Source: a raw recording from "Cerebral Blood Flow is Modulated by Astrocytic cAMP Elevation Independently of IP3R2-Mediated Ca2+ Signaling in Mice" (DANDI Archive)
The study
The authors express bPAC, a bacterial enzyme that makes cAMP under blue light, in mouse cortical astrocytes by AAV. They ask whether raising astrocyte cAMP changes vessel diameter, and whether this needs calcium release through the IP3 receptor type 2.

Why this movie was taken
It is one of many recordings of astrocyte calcium in bPAC and control mice given blue pulses of different lengths (200 ms, 1 s or 3 s). This is a bPAC mouse, female C57BL/6j, 10 weeks, under ketamine-xylazine, given a 3 s pulse. Somatosensory cortex is seen from above. Left: fluorescence of a red astrocytic calcium indicator (560 nm excitation), brighter when calcium rises; vessels are dark. Right: smoothed change from the first 14 s, mid-grey none, white +34.7%, black -34.7%. Blue light is on from 14.2 to 17.2 s; the even flash then is light leaking into the camera. The clip is an excerpt, 0 to 89.4 s, 0.6 s per frame (three raw frames averaged). Single cells are not resolved. Blood volume, movement and uncorrected bleaching also alter brightness. Scale not recorded.

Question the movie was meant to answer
Does the astrocyte calcium signal change after the blue pulse and, if so, when, where and in which direction?

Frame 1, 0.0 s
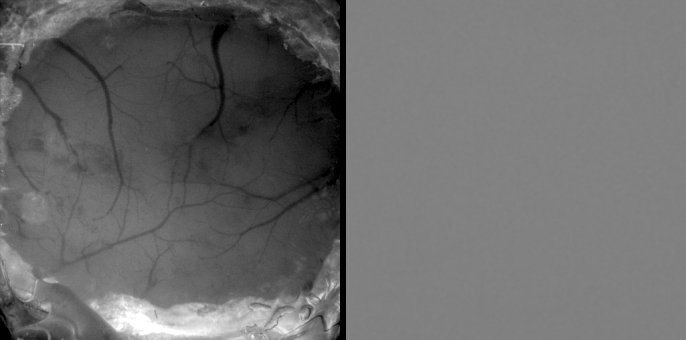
The astrocytes here tile the somatosensory cortex, each contacting many synapses and wrapping nearby vessels with endfeet, so they are placed to link neural activity to blood flow. Their calcium signals come largely from the endoplasmic reticulum through IP3 receptor type 2, usually downstream of Gq-coupled receptors. cAMP is a separate messenger, normally raised by Gs-coupled receptors, such as those for noradrenaline or adenosine. bPAC bypasses those receptors, so the blue pulse will ask whether cAMP made inside astrocytes is enough to change their calcium. In other work bPAC stays active for seconds after light-off, so any response could outlast the pulse.

At this moment the astrocyte population is at rest: the change map is almost uniformly mid-grey, with no wave or local hotspot, and the fluorescence is close to its pre-pulse average. Xylazine suppresses noradrenaline release, which probably helps keep the cells quiet, although events in single astrocytes would be averaged out here. The branching pial vessels stand out as dark because haemoglobin absorbs light and blood lacks the indicator. A change in blood volume could therefore also alter the signal. Indicator brightness is uneven across the cortex, so resting intensity does not by itself map calcium level.

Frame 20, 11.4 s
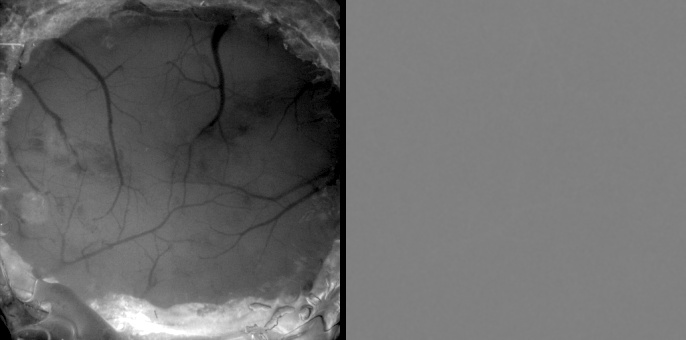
The astrocyte population stays quiet through the 11 s before the pulse. The change map remains close to mid-grey, with no wave, hotspot or synchronous rise, and any dimming is very slight and even across the cortex, as bleaching would produce. The pial vessels keep the same apparent calibre, so there is no sign of a large swing in blood volume or of tissue movement that could mimic a calcium change.

This flatness shows stability, not low calcium: the reference is taken from this same period, so a steady resting level of any height would look grey. Asynchronous microdomain events in fine processes, common in astrocytes in other work, could also continue unseen. Because no spontaneous population-wide event is under way shortly before the light, a large change after the pulse would be easier to attribute to the pulse, although control mice are still needed to separate bPAC's cAMP from effects of the light itself.

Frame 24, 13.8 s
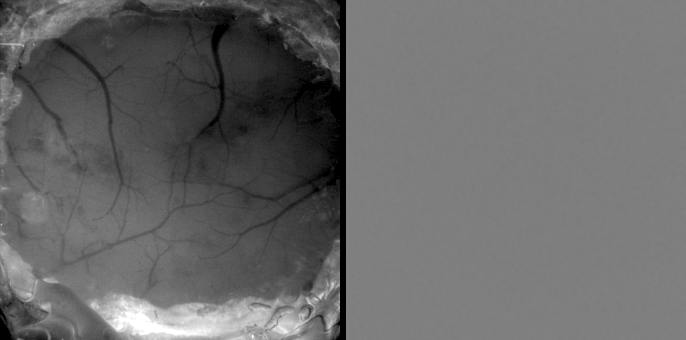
The astrocytes remain at rest right up to the blue pulse. No wave, hotspot or synchronous calcium rise appears in the change map, which differs from 11.4 s by no more than a faint, even dimming close to frame-to-frame flicker. The pial vessels also hold their calibre, so neither the astrocyte population nor the larger surface vessels are visibly drifting toward a response before the light arrives.

At this point bPAC should be nearly inactive. Its dark activity is low in other work, and any small leak of cAMP would be part of this steady baseline and so invisible here. The IP3 receptor type 2 stores are probably loaded but not releasing in a coordinated way, though the recording reports only indicator fluorescence, not cAMP or store content. This is the last view before light-on, so it fixes the starting point for judging the timing and direction of whatever follows.

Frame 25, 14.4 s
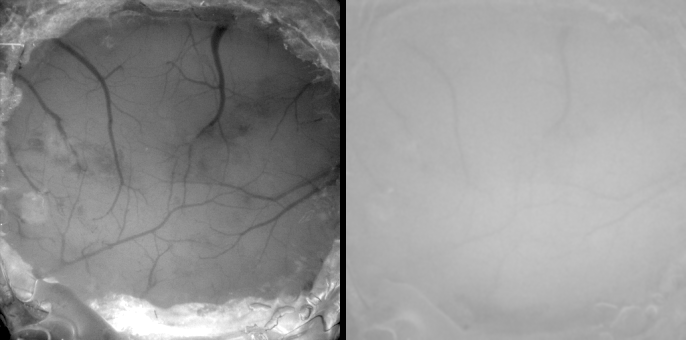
Blue light has now reached the cortex, so the astrocytes' bPAC should be starting to convert ATP to cAMP, although no calcium response can be read yet. The sudden brightening, about 14-17% over the cortex and 10-12% over most of the margins, is best explained by blue light leaking into the camera. It appears within one frame and extends over the margins outside the exposed cortex, where no astrocyte response is expected. It is weaker along the pial vessels, probably because illumination is uneven and haemoglobin absorbs blue light strongly. The vessel imprint is therefore not evidence of dilation, and the vessels keep their apparent calibre.

In other work, bPAC's flavin domain switches on rapidly, but cAMP must accumulate before it can act through PKA or Epac, either of which could influence IP3 receptor release. Because the light started at 14.2 s, this frame should already carry close to the full leak. A steady leak would stay at this level while the light is on, so any further rise confined to the cortex would have to come from the tissue.

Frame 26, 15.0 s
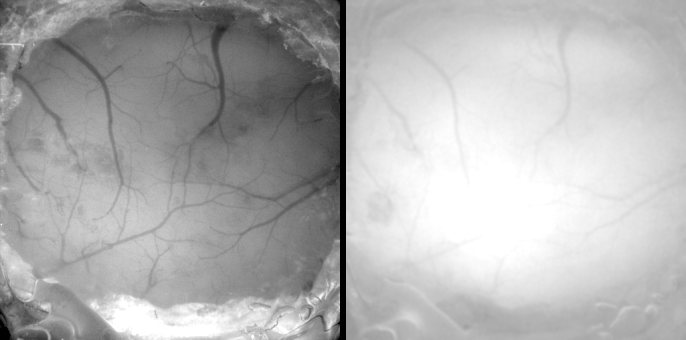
The astrocyte signal is probably already rising, about 0.8 s into the pulse. Brightness over mid-cortex and the side with brighter resting fluorescence roughly doubles within 0.6 s, and the opposite side gains by about 60%, whereas margins away from the cortex gain only about 10-30%. Steady leak cannot grow like that, so beneath it the tissue has added roughly 17-20% over mid-cortex and the brighter side and about 10% on the opposite side. In another recording of this mouse, given only a 0.2 s pulse, a similar rise appears at this same delay with the light already off.

The response is broad from the start, with no travelling front. It is strongest over mid-cortex and the brighter side, where light dose, expression or bPAC activity may be greatest. A round patch near the edge of the window, slightly bright at rest, now stands out because it gains less than its surroundings; the leak alone barely marked it. The pial vessels hold their calibre, so no early dilation or constriction is visible. A calcium rise this early would require cAMP to act within a second, perhaps through PKA or Epac, but the movie reports neither.

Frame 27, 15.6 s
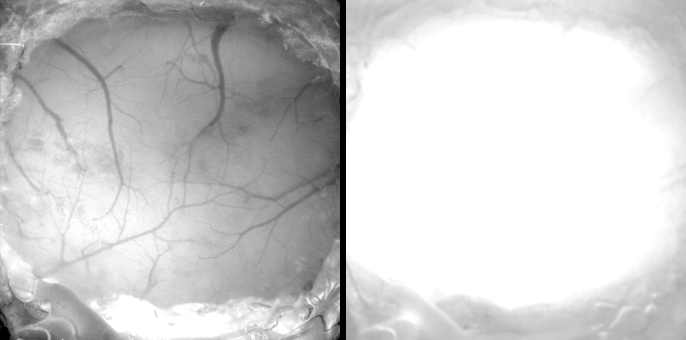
The astrocytes show a rapid, widespread calcium rise while the blue light is still on. In 0.6 s nearly the whole exposed cortex passes +34.7%. With the steady leak removed, the fluorescence image gives about +45% on the side with brighter resting fluorescence, +37% at mid-cortex and +24% opposite. Both sides climb together, within about 0.1 s of each other, so this looks like simultaneous activation by light rather than a wave passing from astrocyte to astrocyte. The margins gain much less, as scattered tissue fluorescence would predict.

The speed fits bPAC: in neurons, cAMP-gated currents driven by it peak about 1.2 s after a brief flash (PMC8522238). cAMP, perhaps through PKA or Epac, would then promote release through IP3 receptor type 2, although this frame cannot identify the pathway. Some red indicators brighten under blue light without calcium, R-GECO1 by up to about twofold (PMC3586699). Control mice given 0.2 or 1 s of light show the leak but no such climb, which makes that explanation less likely here. Pial vessels hold their calibre, so surface dilation or constriction does not explain the rise.

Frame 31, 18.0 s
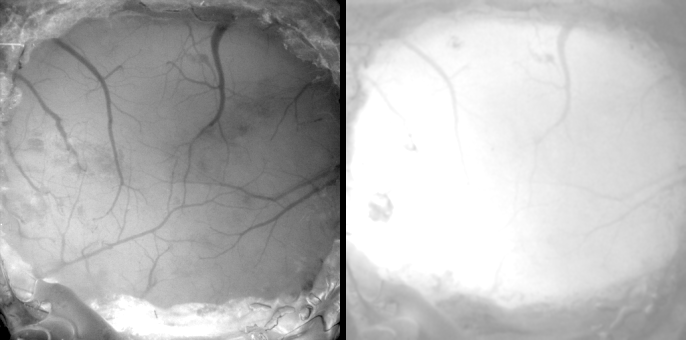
The astrocyte signal has already passed its peak and is falling, though it remains strongly raised about 0.8 s after light-off. With the leak removed it was highest at about 16.2 s, 2 s after light-on: near +52% on the side with brighter resting fluorescence, +41% at mid-cortex and +28% opposite. It then eased by 1-3 percentage points by 16.8 s while the light was still on and the leak in the margins held steady. The abrupt drop at light-off is almost all loss of leak, leaving about +40%, +31% and +23% at 18.0 s.

A calcium rise that begins to decline under continued light fits store depletion, receptor inactivation or pumps catching up with release. A light-altered indicator would be expected to keep building or hold steady instead. In this mouse a 0.2 s pulse also gave a rise that continued for about 2 s in the dark, which photoactivation alone does not explain.

The rise is uneven but shows no travelling wavefront. The gradient follows resting brightness, so expression, light dose or a constant background diluting dimmer tissue could produce it. Pial vessels show a smaller fractional rise but keep their apparent calibre. bPAC may still be making cAMP.

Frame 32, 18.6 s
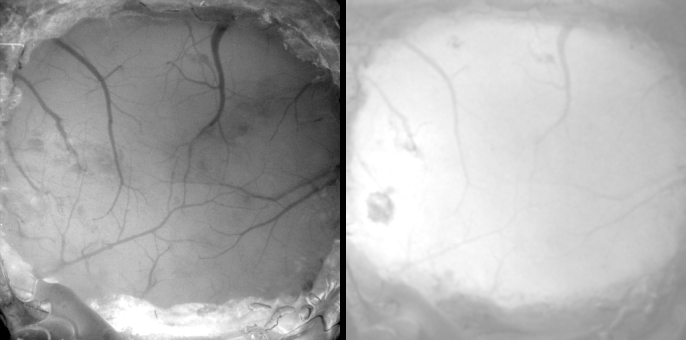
The astrocyte signal is now falling across the whole exposed cortex, about 1.4 s after light-off. The side with brighter resting fluorescence has slipped from about +40% to +33-35%, mid-cortex from +31% to +26%, and the opposite side from +23% to +20%. The region above +34.7% has shrunk toward the brighter side, but this is a shared decline passing below the display ceiling, not a retreating wave. Small patches there remain less raised than their surroundings, possibly reflecting weaker expression or altered tissue.

If this is calcium, pumps such as SERCA and PMCA are probably removing it faster than release replaces it. bPAC is likely still active, so cAMP need not have fallen. Because the decline had already begun before light-off, the end of the light did not set its start, which is harder to reconcile with an indicator simply relaxing in the dark. Pial vessels re-emerge from clipping at nearly unchanged calibre, so they show no large constriction.

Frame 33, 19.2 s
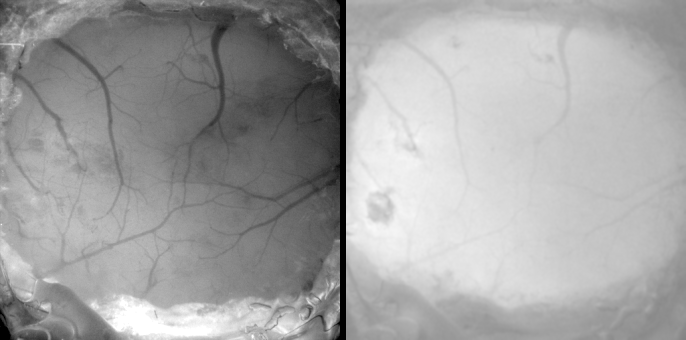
The astrocyte signal keeps falling across the whole exposed cortex, about 2 s after light-off. The opposite side, dimmer at rest, has slipped from about +20% to +17% and mid-cortex from +26% to +22%, so the decline looks like a smooth relaxation lasting seconds. Nearly all the cortex is now below the display ceiling, revealing a gradual slope up to about +28-30% on the side with brighter resting fluorescence. Tissue on both sides falls together, with no travelling front, which argues against a calcium wave passing from astrocyte to astrocyte during this interval.

If calcium is falling, clearance is outpacing release everywhere, even though bPAC's cAMP probably persists for longer: in neurons a bPAC-driven cAMP signal took about 10 s to halve (PMC8522238). Calcium would then not simply be tracking cAMP, and store depletion or receptor inactivation may limit release. The slope may reflect light dose, expression or background light. The less-raised patches stay in place, and pial vessels keep their calibre. Whether the signal returns to baseline, undershoots or rises again will be more informative.

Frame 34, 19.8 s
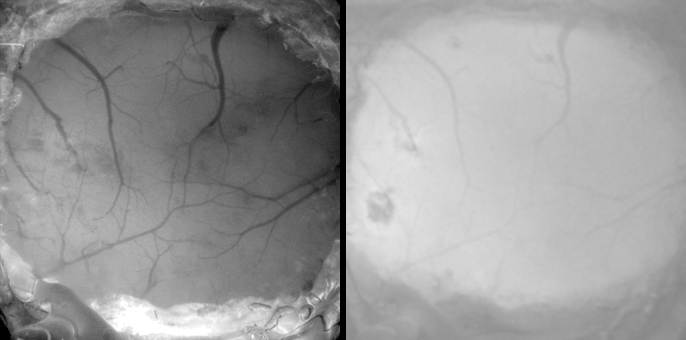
The astrocyte signal keeps relaxing across the whole exposed cortex, now about 2.6 s after light-off. The side with brighter resting fluorescence falls from about +29% to +24%, mid-cortex from +22% to +19% and the opposite side from +17% to +14%. Each loses roughly a sixth of its remaining rise, so the gradient shrinks without moving. This looks like one process running at the same rate everywhere, with only its amplitude differing by place.

The last few steps fit a decay with a time constant near 3.5 s, if the signal is heading back to baseline, or nearer 2 s if it is settling on a raised plateau. Pump clearance of calcium could produce that, and a shared rate is what similar astrocytes activated at the same moment would give. A light-altered indicator would also share one rate, but in R-GECO1 the photoactivated state halves in under 1 s (PMC3586699), faster than this decline. Which indicator is used here is not stated, so that comparison is only a guide. Pial vessels hold their calibre, and no secondary calcium response to cAMP is visible yet.

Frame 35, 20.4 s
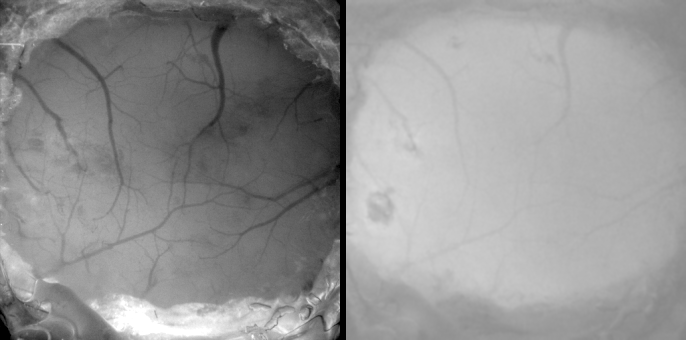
The astrocyte signal continues to relax across the whole exposed cortex, about 3.2 s after light-off. The side with brighter resting fluorescence falls from about +24% to +20-21%, mid-cortex from +19% to +16% and the opposite side from +14% to +12%. These are similar fractions again, so the single shared decay still fits, probably calcium clearance. The patches that responded less stay in place, and no second calcium rise is visible.

The vasculature may be starting to change. As the tissue signal falls, vessel imprints in the change map should fade, yet the long vessel crossing the lower cortex and some fine branches stand out slightly more, while the large upper vessels fade as expected. Slight dilation would do this by adding absorbing haemoglobin, perhaps driven by astrocyte cAMP. The long vessel measures about 3% wider than before the pulse, hardly beyond its own pre-pulse scatter of about 2%. The tissue itself has not shifted measurably, so movement is an unlikely cause. Whether this imprint strengthens will be the test.

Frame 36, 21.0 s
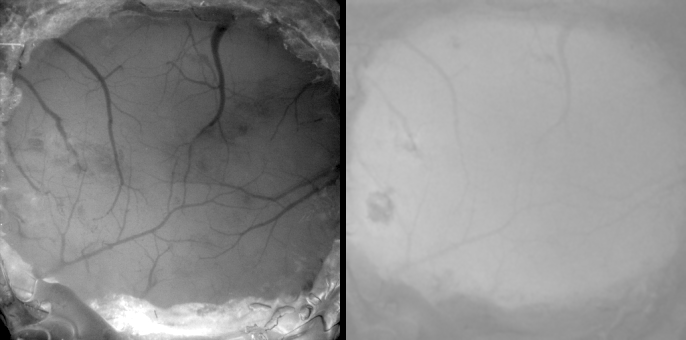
The astrocyte signal keeps relaxing across the whole exposed cortex, now about 3.8 s after light-off. The side with brighter resting fluorescence falls from about +20-21% to +17-18%, mid-cortex from +16% to +13% and the opposite side from +12% to +10%. These similar fractions still fit one shared decay, most simply calcium clearance, and no second calcium rise interrupts it.

The hint of a vascular change holds up. The long lower vessel and some fine branches stay as distinct as before, although a fixed imprint should fade with the tissue signal, and the long vessel measures 4-5% wider than before the pulse, about twice its usual scatter. The branches appear as single dark lines without paired bright edges, which favours extra absorbing blood over sideways tissue movement. Slight dilation is therefore somewhat more likely, perhaps through astrocyte cAMP, but blue light can also relax arterioles in mice without any light-sensitive protein (PMC5290324). Any added blood would also dim the tissue, so part of this decline may not be astrocytic.

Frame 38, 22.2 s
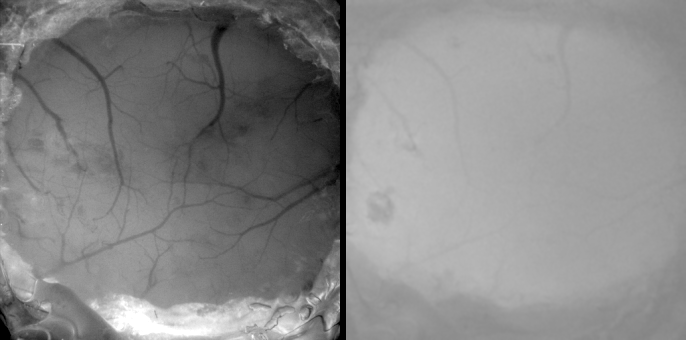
The astrocyte signal is still relaxing about 5 s after light-off, but the decline has started to slow. The side with brighter resting fluorescence falls from about +17-18% to roughly +15%, mid-cortex from +13% to +11% and the opposite side from +10% to +8%, losing about 7-11% of the remaining rise per frame where it had been losing about 16%. Both sides still sink together with no front or second rise. Clearance may be nearing balance with a weaker, continuing calcium release, for which bPAC's lingering cAMP is a plausible source. No separate delayed release is visible.

The suspected dilation is not sustained: the long lower vessel fades and several fine branches almost vanish from the change map, and the long vessel is back near its earlier width. A brief shift from breathing, pulse or spontaneous vessel tone is more likely than cAMP-driven dilation, which would probably build over several seconds. The large upper vessels remain faintly imprinted, as expected where indicator-free blood gains less signal than tissue. A slower vascular response could still follow.

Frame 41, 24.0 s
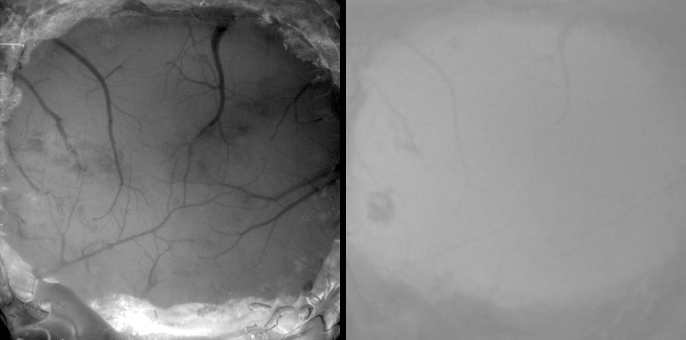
The astrocyte signal is still falling about 6.8 s after light-off, but much more slowly. The side with brighter resting fluorescence slips from about +15% to roughly +12-13%, mid-cortex from +11% to +9% and the opposite side from +8% to around +6%. A 3.5 s decay to baseline would have left nearer +9% and +5%, so a single decay no longer describes the response, and the brighter side seems to keep proportionally a little more of its rise.

A slower component is therefore emerging. Calcium release sustained by lingering cAMP could slow the return, strongest where light or expression is greatest. Slow recovery of a light-altered indicator could also do so, but control mice given 0.2 or 1 s of light show no such tail. The signal slows without rising again, so it does not yet show a separate cAMP-driven response.

The long lower vessel fades further in the change map and others flicker only slightly, so no sustained dilation is evident.

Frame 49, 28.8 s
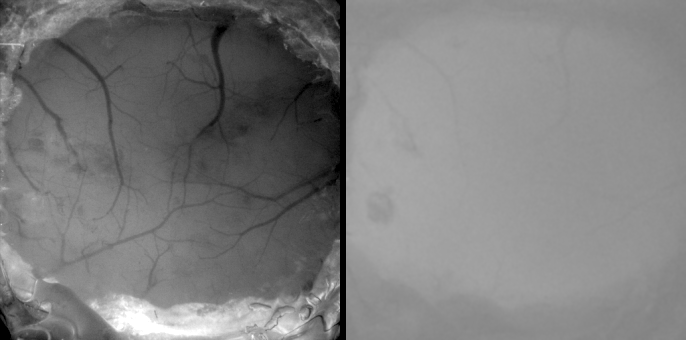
The astrocyte signal has entered a slow phase. By 11.6 s after light-off the side with brighter resting fluorescence has eased from about +12-13% to roughly +10%, and the opposite side from about +6% to +5%. A 3.5 s decay to baseline would have left only about +3% and +2%, so the slower component suspected at 24.0 s is now well supported. The decline is gradual, with no front, hotspot or second rise.

Lingering cAMP could be sustaining calcium release or slowing its clearance. In neurons a bPAC-driven cAMP signal takes about 10 s to halve after a brief flash (PMC8522238), and PKA's effects can last longer. A slowly recovering indicator is less likely, since control mice given 0.2 or 1 s of light show no such residual, though none received the 3 s dose.

The long lower vessel's imprint has almost gone and the upper ones are fainter, as expected when the contrast between tissue gain and blood shrinks. Sustained dilation should instead have darkened them, so no lasting vascular response is evident yet.

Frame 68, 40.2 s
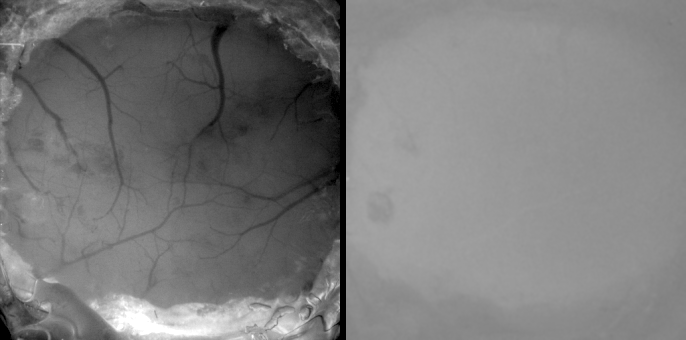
The astrocyte signal now declines only slowly: over 11.4 s the side with brighter resting fluorescence goes from about +10% to roughly +9%, and the opposite side loses less than a percentage point. Around this trend the whole cortex swings together by about one to two points, dipping near 30 s and cresting near 32 and 39-40 s. Some 23 s after light-off the cortex is still clearly above its pre-pulse level, with no wave or hotspot. The early relaxation therefore leads into a component lasting tens of seconds or longer.

Astrocytes could hold calcium up this long if cAMP and its PKA targets outlast bPAC activity, giving weak release that nearly balances clearance. The shared swings could be waxing and waning calcium, blood volume or both. The less-raised round patch stays fixed.

The long lower vessel now looks faintly lighter than the tissue, opposite to the contrast seen soon after light-off, and is palest at the 39-40 s crest. Less blood there would do this, but vessel imprints flickered throughout, so it is weak evidence of constriction. Sustained dilation of the surface vessels is still not evident.

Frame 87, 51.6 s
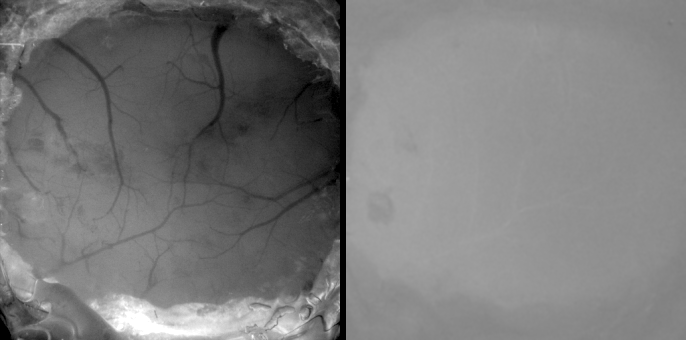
The astrocytes still hold a raised signal about 34 s after light-off, near +8-9% on the side with brighter resting fluorescence and about +4% opposite, but it swings. On the brighter side it dips to about +6-7% between 43 and 48 s and climbs back to a crest near +9% at about 52 s, with the opposite side following at roughly half the size. Swings this large were absent before the pulse, when the cortex varied by only a few tenths of a percent around its drift. The underlying component fits calcium held up by long-lived cAMP signalling. No travelling wave accompanies it.

The vessels swing with the tissue. The long lower vessel and several fine branches now show as pale single lines, clearer than at 40.2 s, after nearly vanishing while the tissue was dimmer. Less absorbing blood would lighten vessels and tissue together, and the long vessel measures about 4% narrower than before the pulse, only about twice its usual scatter. Calcium in endfeet could also trace vessels, but endfeet are not resolved here. Because the pale lines come and go, I would call this possible slight constriction only if it persists.

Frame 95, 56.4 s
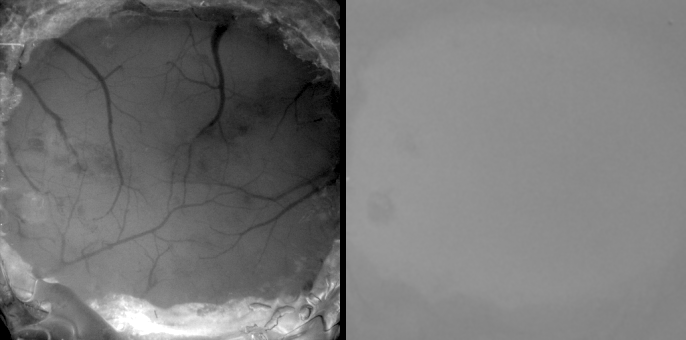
The astrocytes keep a raised signal about 39 s after light-off, but the whole exposed cortex has dimmed, from a crest near +9% at 52 s to roughly +6% on the side with brighter resting fluorescence and from about +4-5% to +3% opposite. Most of this drop falls between about 52 and 55 s, with no front or second rise. The absolute loss is larger where the pulse response was larger.

The pale lines along the long lower vessel and fine branches fade over the same few seconds, so the possible constriction at 51.6 s did not persist. Vessels and tissue have now dimmed together, as they had brightened together. A little more absorbing blood would do both, so a spontaneous swing in vascular tone probably accounts for part of the drop. Falling calcium in endfeet and parenchyma could look alike, and sharing the response's own spatial pattern keeps that possibility open. No vessel visibly widens. The slow component beneath is probably eroding only gradually, and a dip this small could still reverse.

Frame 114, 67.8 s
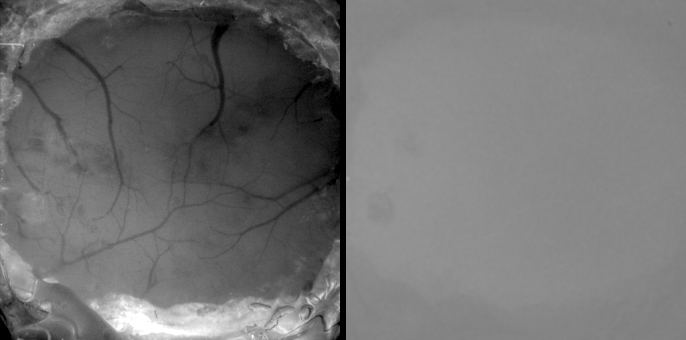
The astrocytes hold a small raised signal about 51 s after light-off, with no wave or hotspot. The whole exposed cortex recovers around 60-62 s, by one to two percentage points on the side with brighter resting fluorescence and less than one opposite, then slips to roughly +5% on the brighter side, just below its 56.4 s level. The recovery shows that at least part of the drop before 56.4 s was a reversible swing rather than steady erosion.

A faint pale vessel trace near 62 s, fading again by 67 s, fits slightly less absorbing blood at the crest. Throughout the slow phase the long vessel pales when the tissue brightens, so blood volume probably contributes. Yet the swings are larger where the pulse response was larger and exceed those before the pulse, so weak synchronous calcium changes could contribute too. No vessel clearly changes calibre. The slow component beneath, most simply calcium sustained by cAMP signalling, is still declining gradually. Bleaching would also pull the signal down, so the true residual may be somewhat larger than it appears.

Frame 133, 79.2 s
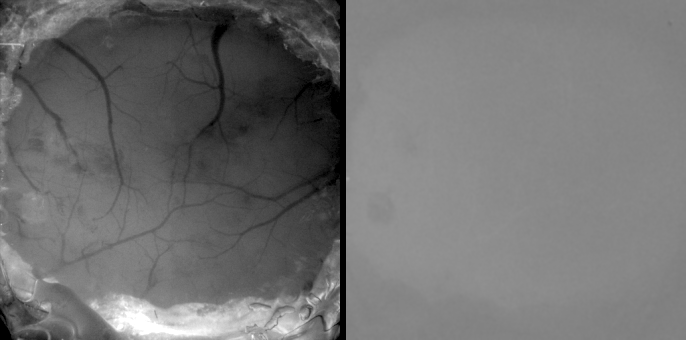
The astrocytes keep a small residual signal about 62 s after light-off, now near +4-5% on the side with brighter resting fluorescence and about +2% opposite. The net loss over 11.4 s is at most about a percentage point, no larger than the short-term swings, with no front, hotspot or delayed rise. The less-raised round patch stays fixed, so the response pattern is fading rather than spreading.

A faint pale trace of the long lower vessel comes and goes, visible near 69.6 s and again around 77-80 s. Together with the earlier traces, this fits repeated small swings in blood volume, perhaps the slow spontaneous vasomotion seen in other work, better than a lasting response to astrocyte cAMP. No vessel clearly changes calibre. The residual is most simply cAMP-sustained calcium; slow indicator recovery is less likely, given that control mice with shorter pulses show no tail. Bleaching adds to the slow decline.

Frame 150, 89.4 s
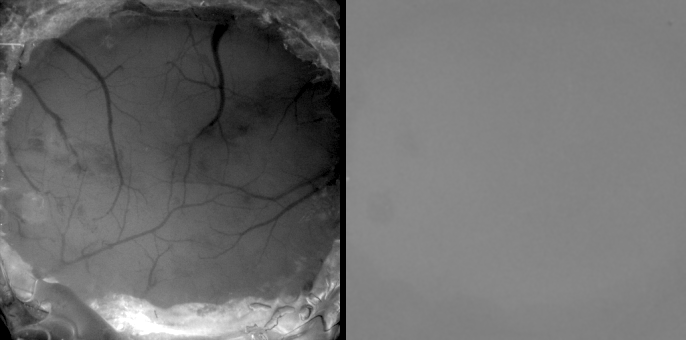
The astrocyte signal has nearly returned to its pre-pulse level about 72 s after light-off. The side with brighter resting fluorescence drifts from about +4-5% to roughly +3%, with small reversible dips and recoveries of about a point on the way, and the opposite side lies close to +1%. No front or delayed rise appears, and the pial vessels keep close to their starting calibre. Control mice dim by about 4-6% over the same time, so bleaching may hide a somewhat larger residual.

The less-raised round patch fades as its surroundings approach baseline. It is slightly bright at rest but its absolute gain is also smaller, so added calcium-insensitive fluorescence alone would not explain it; altered tissue with fewer responding astrocytes is more likely.

Overall, the cortex brightened broadly during the pulse, peaked about 2 s after light-on, relaxed within seconds, then declined over about a minute. That fits a calcium rise driven by cAMP. Control mice given shorter pulses show only leak and bleaching, which argues against indicator photoactivation; controls at 3 s and IP3 receptor type 2 knockouts are still needed to fix the dose and the release pathway.

